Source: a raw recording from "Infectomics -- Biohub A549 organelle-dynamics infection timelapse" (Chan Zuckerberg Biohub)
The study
Live A549 human lung adenocarcinoma cells carrying a fluorescent organelle reporter and a viral-infection sensor are imaged over time on Mantis, a label-free and light-sheet microscope. With this marker, uninfected cells (9 fields, well A1) and Zika virus, MOI 5 (9 fields, well B1) were filmed.

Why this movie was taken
It is one field of the uninfected control (no virus or vehicle), part of a collection following organelles during infection; it was not chosen for any event. Top: fluorescence, green = SEC61B (endoplasmic reticulum), magenta = mCherry sensor. From general knowledge, not the record, such sensors are anchored in the endoplasmic reticulum and move into the nucleus when cut by the viral protease. Bottom: label-free phase, same field, one plane. 55 frames, 30 min apart, 3 to 30 h after the other wells were infected; 0.186 µm per pixel. Frames 25 and 39 are empty (black). Fluorescence is a projection that may not span the whole cell depth, with gamma 0.7 and fixed contrast; the brightest parts can saturate. Bleaching, drift and focus are uncorrected. Fields of a well may overlap.

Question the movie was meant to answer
Without virus, how do the cells, their endoplasmic reticulum signal and the sensor's amount and location behave over this period?

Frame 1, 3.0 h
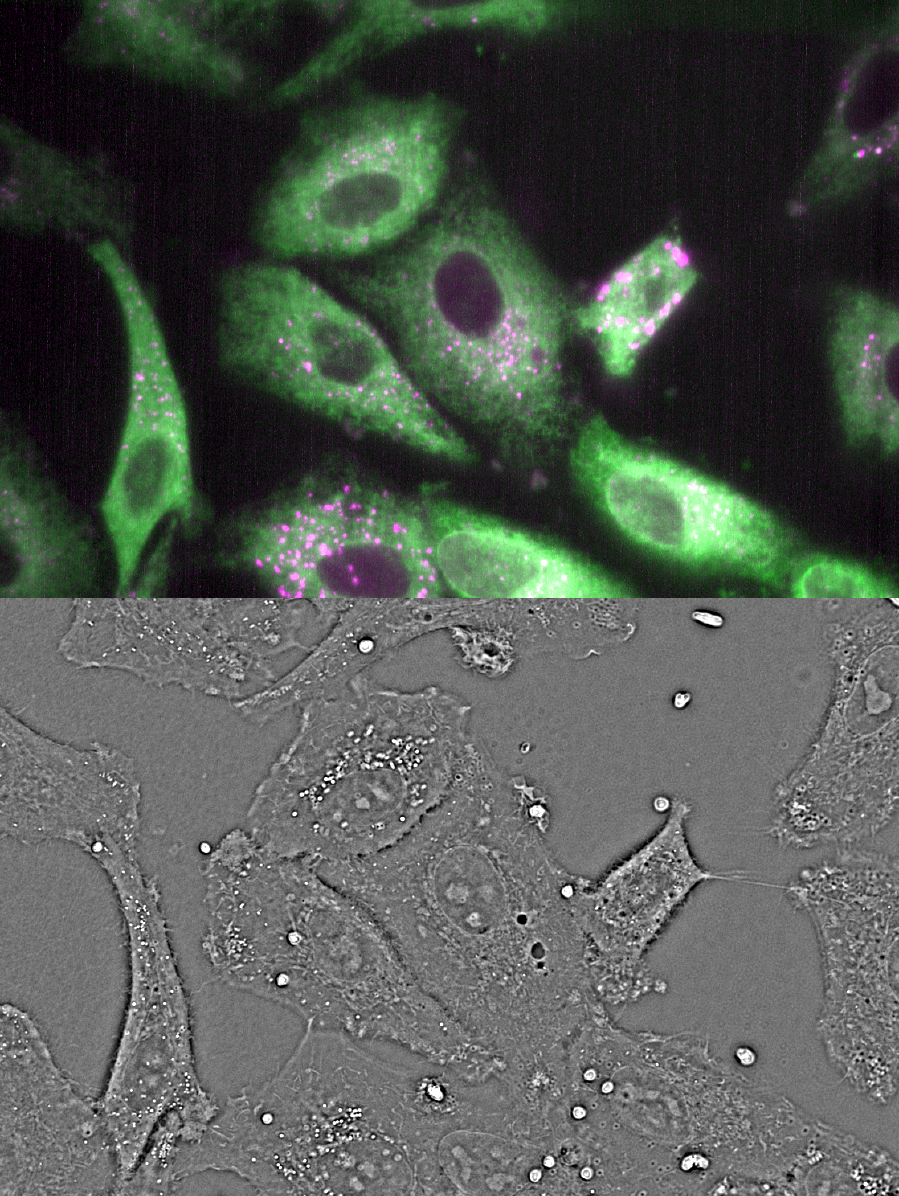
These are A549 cells, a lung adenocarcinoma line with alveolar type II features, spread thinly enough to crawl and divide. SEC61B is a tail-anchored subunit of the translocon, the channel through which new secretory and membrane proteins enter the endoplasmic reticulum (ER), so its reporter outlines that membrane. Zika virus remodels the ER into replication sites, and its protease should cut the sensor free to enter the nucleus. This uninfected well shows what both reporters do without virus.

At 3 h the ER looks intact: SEC61B is dense around nuclei, traces the nuclear envelope in the brightest cells, and thins into a fine mesh at the edge of the flat central cell. Expression varies severalfold between neighbours. The sensor sits mostly in cytoplasmic puncta rather than in an even ER pattern. These are probably lysosomes, where acid-resistant mCherry persists after its fusion protein is degraded, though aggregates are possible. A faint sensor haze already fills a few nuclei, including the central cell's, so weak nuclear signal alone cannot mean infection.

Most cells are well spread, with clear nucleoli. One small, contracted cell carries coarse sensor clumps and a thin tether to a neighbour; it may be stressed, but a single frame cannot show that.

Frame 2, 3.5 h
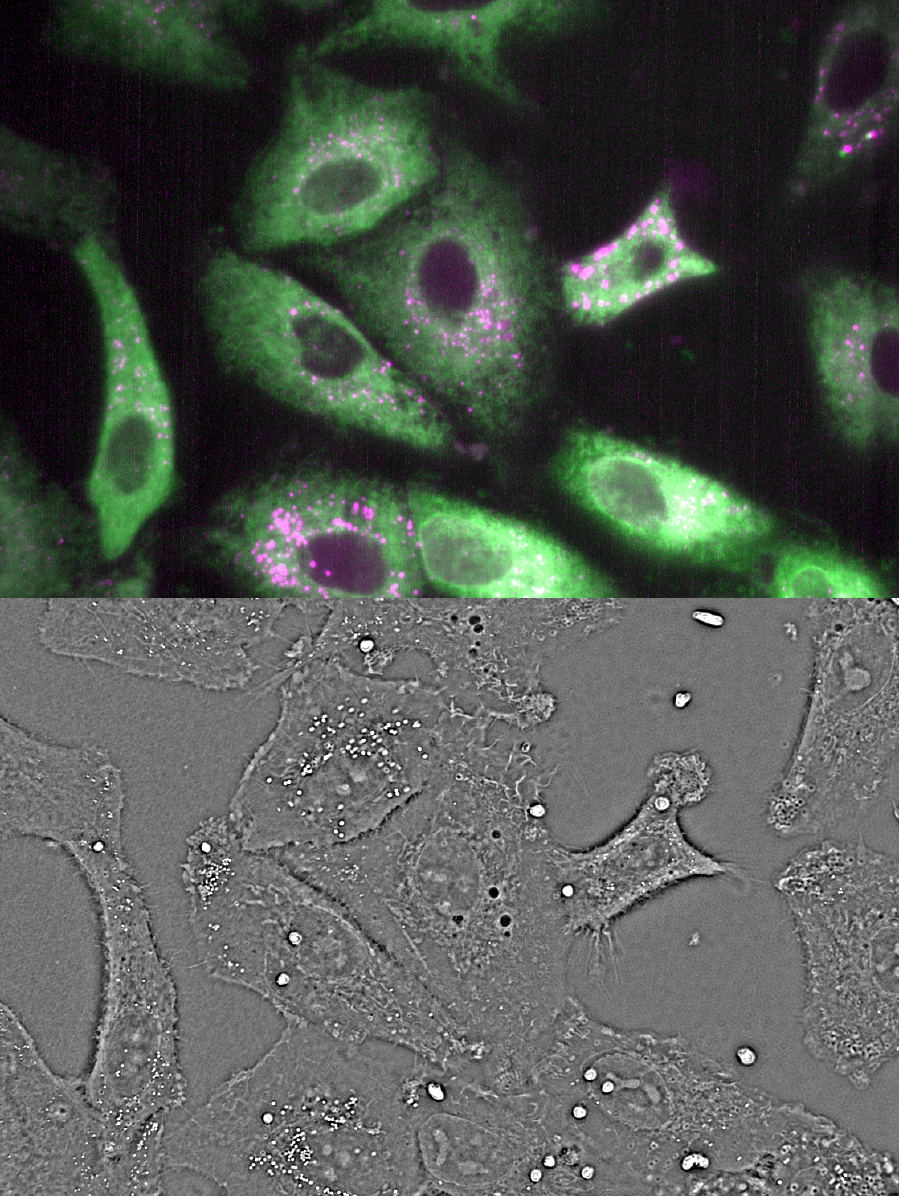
The small contracted cell is crawling: in half an hour it has pushed a ruffled lobe from one tip and pulled in its lower lobe, leaving fine retraction fibres still stuck to the substrate. Its tether still reaches the right-hand neighbour, but is shorter and fainter, and the tip it springs from has become a pointed process. This probably reflects actin-driven protrusion at one end and myosin-driven contraction at the other. Such remodelling weakens my earlier suggestion of stress, although the coarse sensor clumps remain. Its nucleus is now easier to see, with no obvious sensor filling it.

A cell at the upper edge has also sent out a ruffled process, and SEC61B signal extends into it, so the ER follows the new cytoplasm. Most other cells appear displaced together by about 4 µm, which is stage drift rather than migration.

Sensor puncta rearrange around nuclei, clustering more in the lower-left cell, as mobile lysosomes would. Nuclear haze stays in the same cells, with no sign of new nuclear entry.

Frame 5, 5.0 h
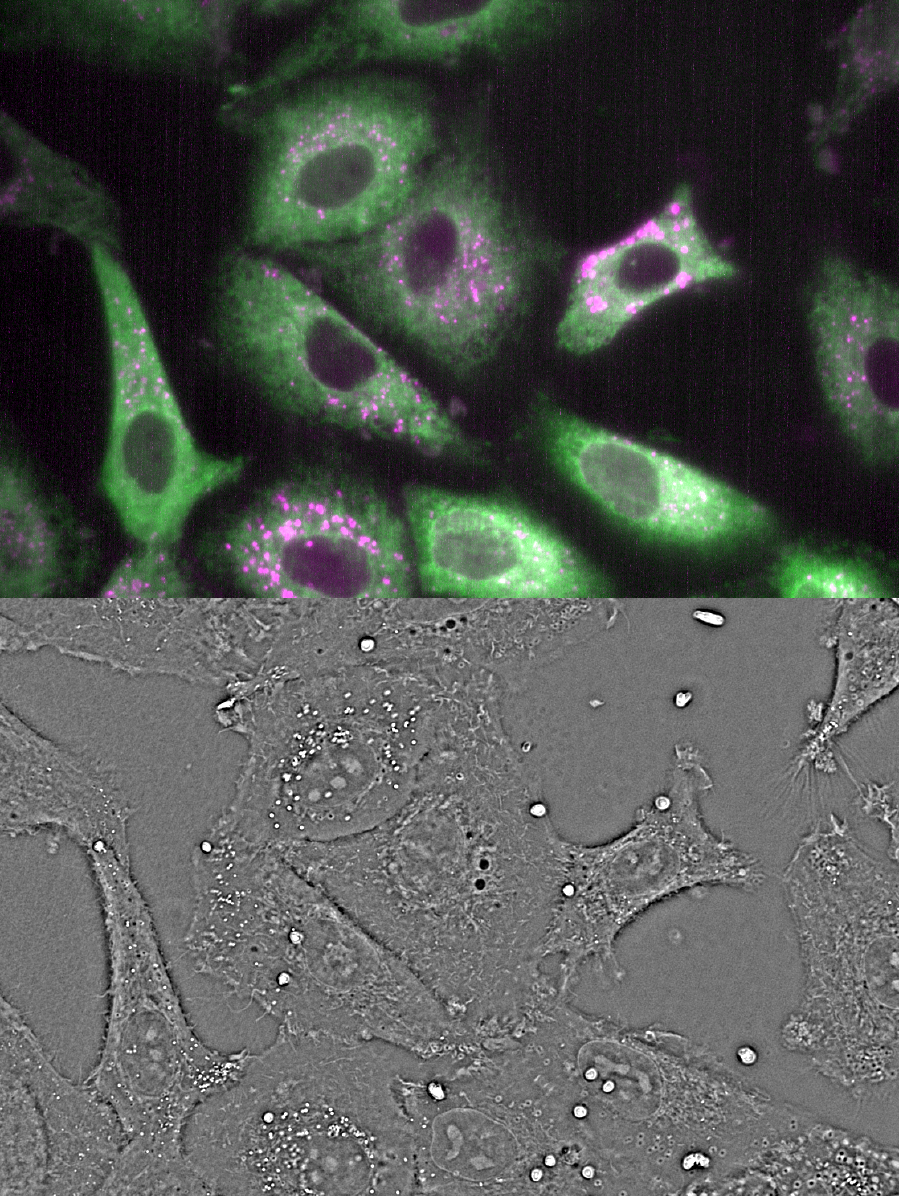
The cells keep trading adhesions for new protrusions, and the ER follows each change of shape. The small cell had lost its tether to the right-hand neighbour by 4.0 h, when it was driving its lower lobe toward the bright neighbour; by 4.5 h that lobe was a thin SEC61B-filled tip. By 5.0 h the tip had pulled back to a blunt end and the upper ruffle had shrunk, so it is probing and spreading more than travelling. The elongated cell at the left began a side process by 4.5 h, which now ends in a ruffle. In the last half hour the upper-right cell pulled in its broad trailing end, leaving a fan of retraction fibres, probably because adhesions gave way under actomyosin tension.

In the small cell, sensor clumps gathered along one edge and look fewer and larger, consistent with lysosomes clustering or fusing. Its nucleus and that of the cell left of centre now look clearer, with a faint sensor haze. SEC61B signal over them fell, so flattening or focus may be unmasking the haze, rather than sensor entering. A single weak sensor spot also becomes visible over the small cell's nucleus.

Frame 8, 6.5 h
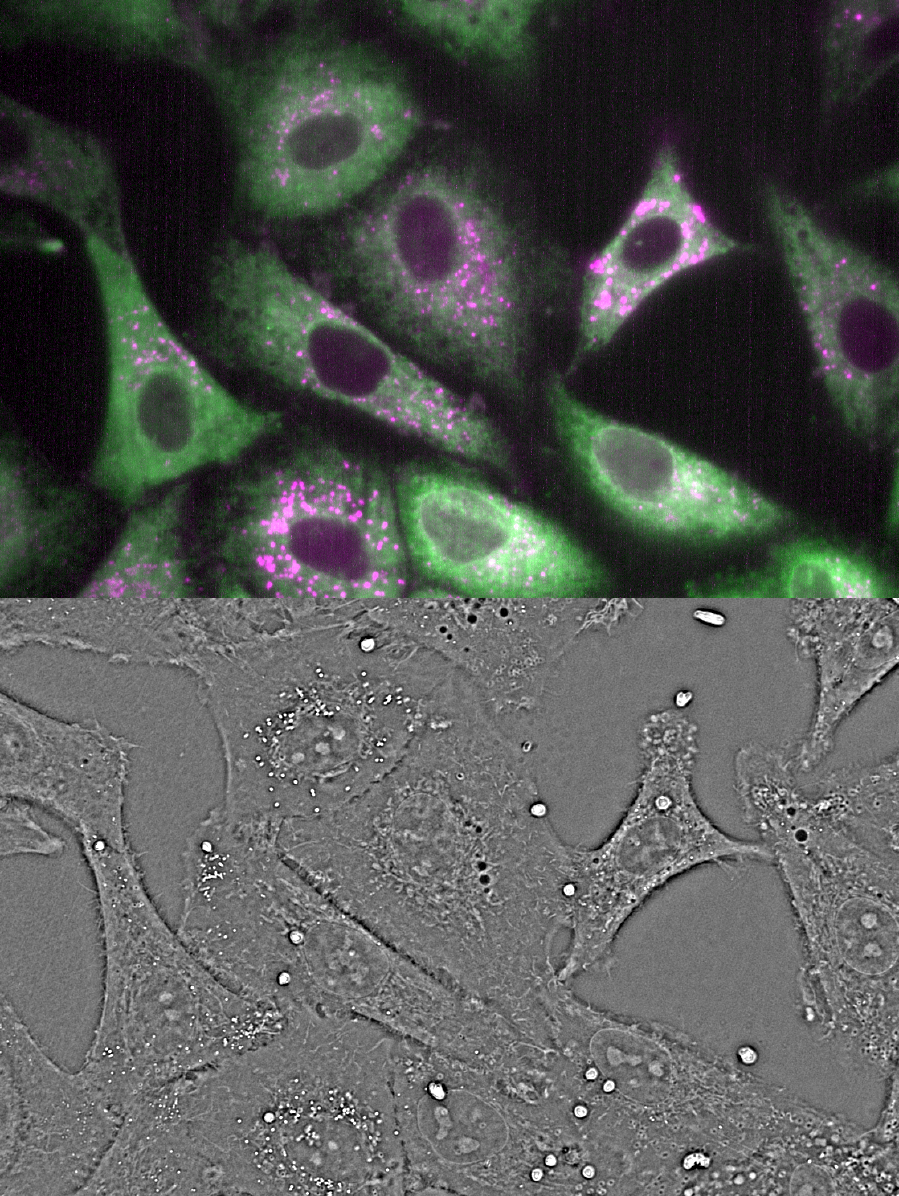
The cells are turning probing protrusions into contacts. The small cell's lower lobe was still ruffling at 5.5 h; by 6.5 h it has become a thin tail reaching the bright neighbour. Its side process now meets the right-hand cell, which pushed out a ruffle that became a broad lobe. The small cell's concave edges suggest actomyosin tension held at a few adhesions. The left cell widened behind its ruffling process, forming a triangle with SEC61B throughout, while the upper-edge cell's earlier process withdrew, so protrusions that do not hold are reabsorbed.

In the small cell, the large sensor clumps have separated into smaller bodies on both sides of the nucleus, so my earlier fusion reading is weaker; reversible clustering fits better. The weak sensor spot over its nucleus keeps its place while these bodies move, so it may be tied to the nucleus. The nucleus left of centre looks larger and darker, with less overlying SEC61B but no clear sensor gain, which supports flattening or focus. The ER remains continuous, and no cell shows new nuclear entry of the sensor.

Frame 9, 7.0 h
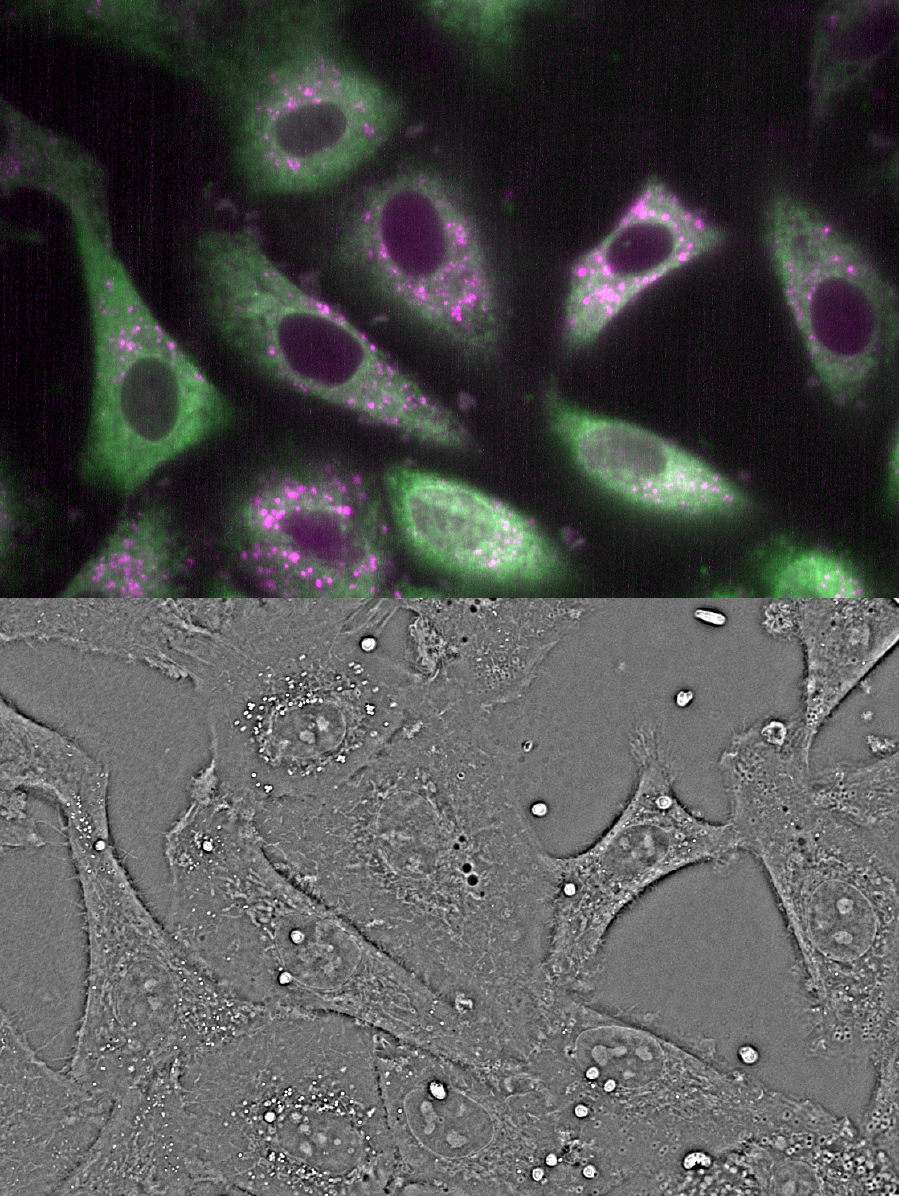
The small cell is consolidating its contacts. Its thin lower tail has filled out into a blunt, broader lobe that still meets the bright neighbour. The process joining the right-hand cell has thickened, while the free upper ruffle has shrunk to a spiky tip with retraction fibres. Adhesions that hold are probably being reinforced under tension as the unattached end withdraws. The elongated cell left of centre is doing the opposite at its upper-left end, pushing out a larger ruffled lobe.

The ER has not collapsed, although the central cell's SEC61B mesh now seems confined around the nucleus: phase still shows that cell fully spread. The fluorescence focus probably moved up, because thin margins fade in several cells while a mottled SEC61B pattern crosses the bright lower cell's nucleus, as ER lying over it would. The sharper, darker nuclei fit this too. Their sensor haze shows no convincing rise, and the puncta remain cytoplasmic.

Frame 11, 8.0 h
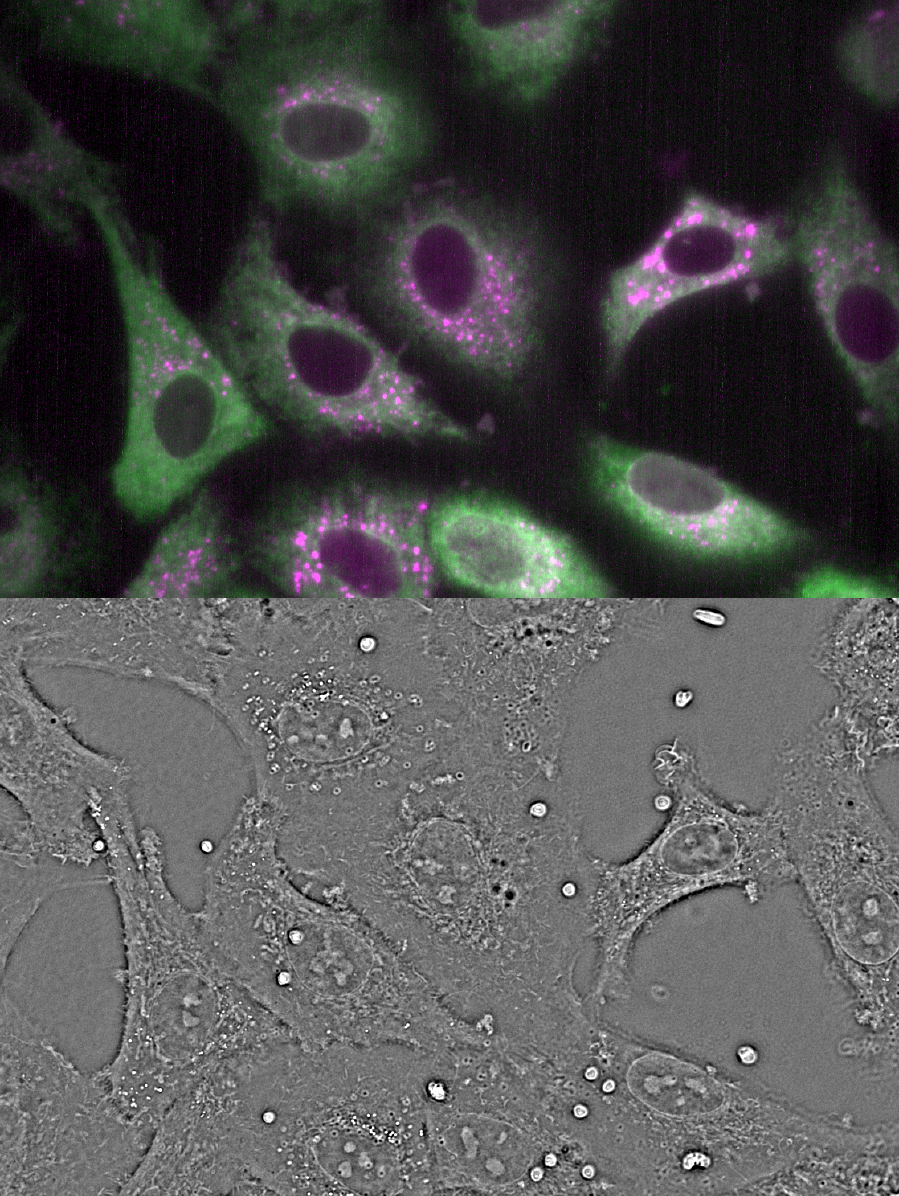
The small cell is pulling between two attachments. Its lower lobe narrowed by 7.5 h and by 8.0 h has become a fine tail still reaching toward the bright neighbour, while the arm meeting the right-hand cell broadened and filled with SEC61B. Its nucleus has turned toward that arm, probably because actomyosin tension is now pulling mainly along it. The free upper end has shrunk to a small curled ruffle. The lower lobe's filling at 7.0 h was therefore temporary, not lasting reinforcement.

The elongated cell left of centre has drawn in its upper-left lobe and become shorter and wider, so that protrusion did not hold either.

SEC61B mesh again spreads beyond the nuclei in the central and upper cells, and the lower bright cell's nucleus is less covered by ER. This supports a focus change at 7.0 h rather than ER contraction. Sensor puncta still regroup beside nuclei, coarsest in the small cell, and no nucleus clearly gains sensor.

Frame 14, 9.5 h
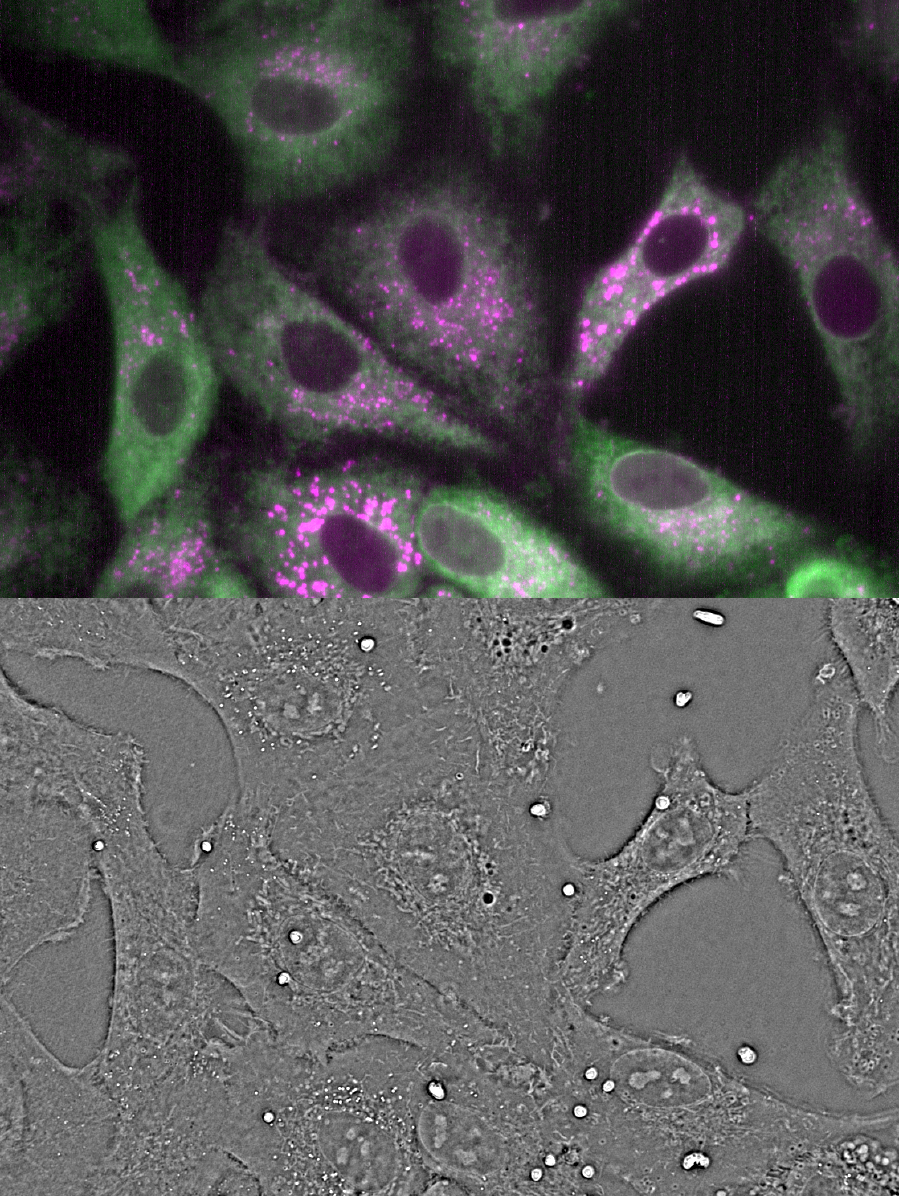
The small cell has switched its main axis from the right-hand arm to the lower tail. That tail filled out steadily from 8.5 h, and by 9.5 h SEC61B runs down to its tip beside the bright neighbour. The nucleus has tilted toward this axis, while the contact with the right-hand cell has narrowed to a thin junction. The pull along the right arm that I inferred at 8.0 h was therefore temporary. The upper ruffle has become a pointed, SEC61B-filled process.

Sensor bodies spread from beside the nucleus through the whole lower lobe, probably carried along microtubules as lysosomes would be. In the lower cell they look coarser and more numerous from 8.5 h, perhaps through accumulation, though a focus change could contribute.

The elongated left cell lost its right-hand corner after 8.5 h and narrowed; fine fibres in the vacated area suggest that adhesions there let go. The ER stays continuous, and nuclear sensor haze does not clearly rise.

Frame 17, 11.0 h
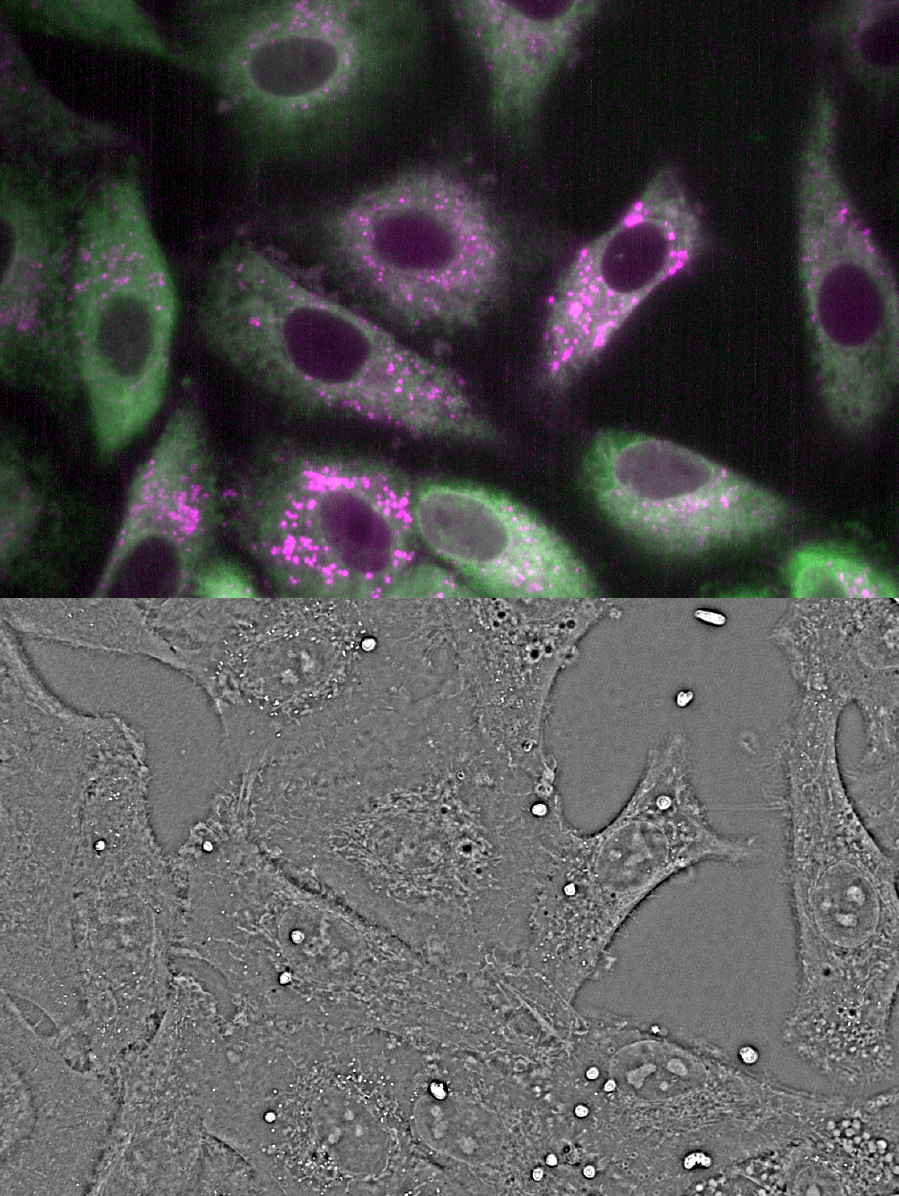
The small cell has lost its right-hand contact. The junction still held at 10.0 h, but by 10.5 h the two cells had parted, with fine strands left between them. The arm has since shrunk to a narrow point while the right-hand cell straightened into a spindle, probably because contractile tension outlasted the adhesion. The lower lobe stays anchored and has widened. At the left, the far-left cell's margin advanced until only a sliver of the gap beside the elongated left cell remained, and a cell below extended a SEC61B-filled process upward.

The central cell's nucleus turned steadily from upright to nearly horizontal, and its sensor puncta spread from one side to surround it. Cytoskeletal forces on the nuclear envelope probably drive the turn, with microtubule transport redistributing the puncta.

SEC61B again looks confined near the central nucleus by 11.0 h although phase shows the cell still spread, so another focus shift is likelier than ER contraction. The sharper, darker nuclei fit that, and none clearly gains sensor.

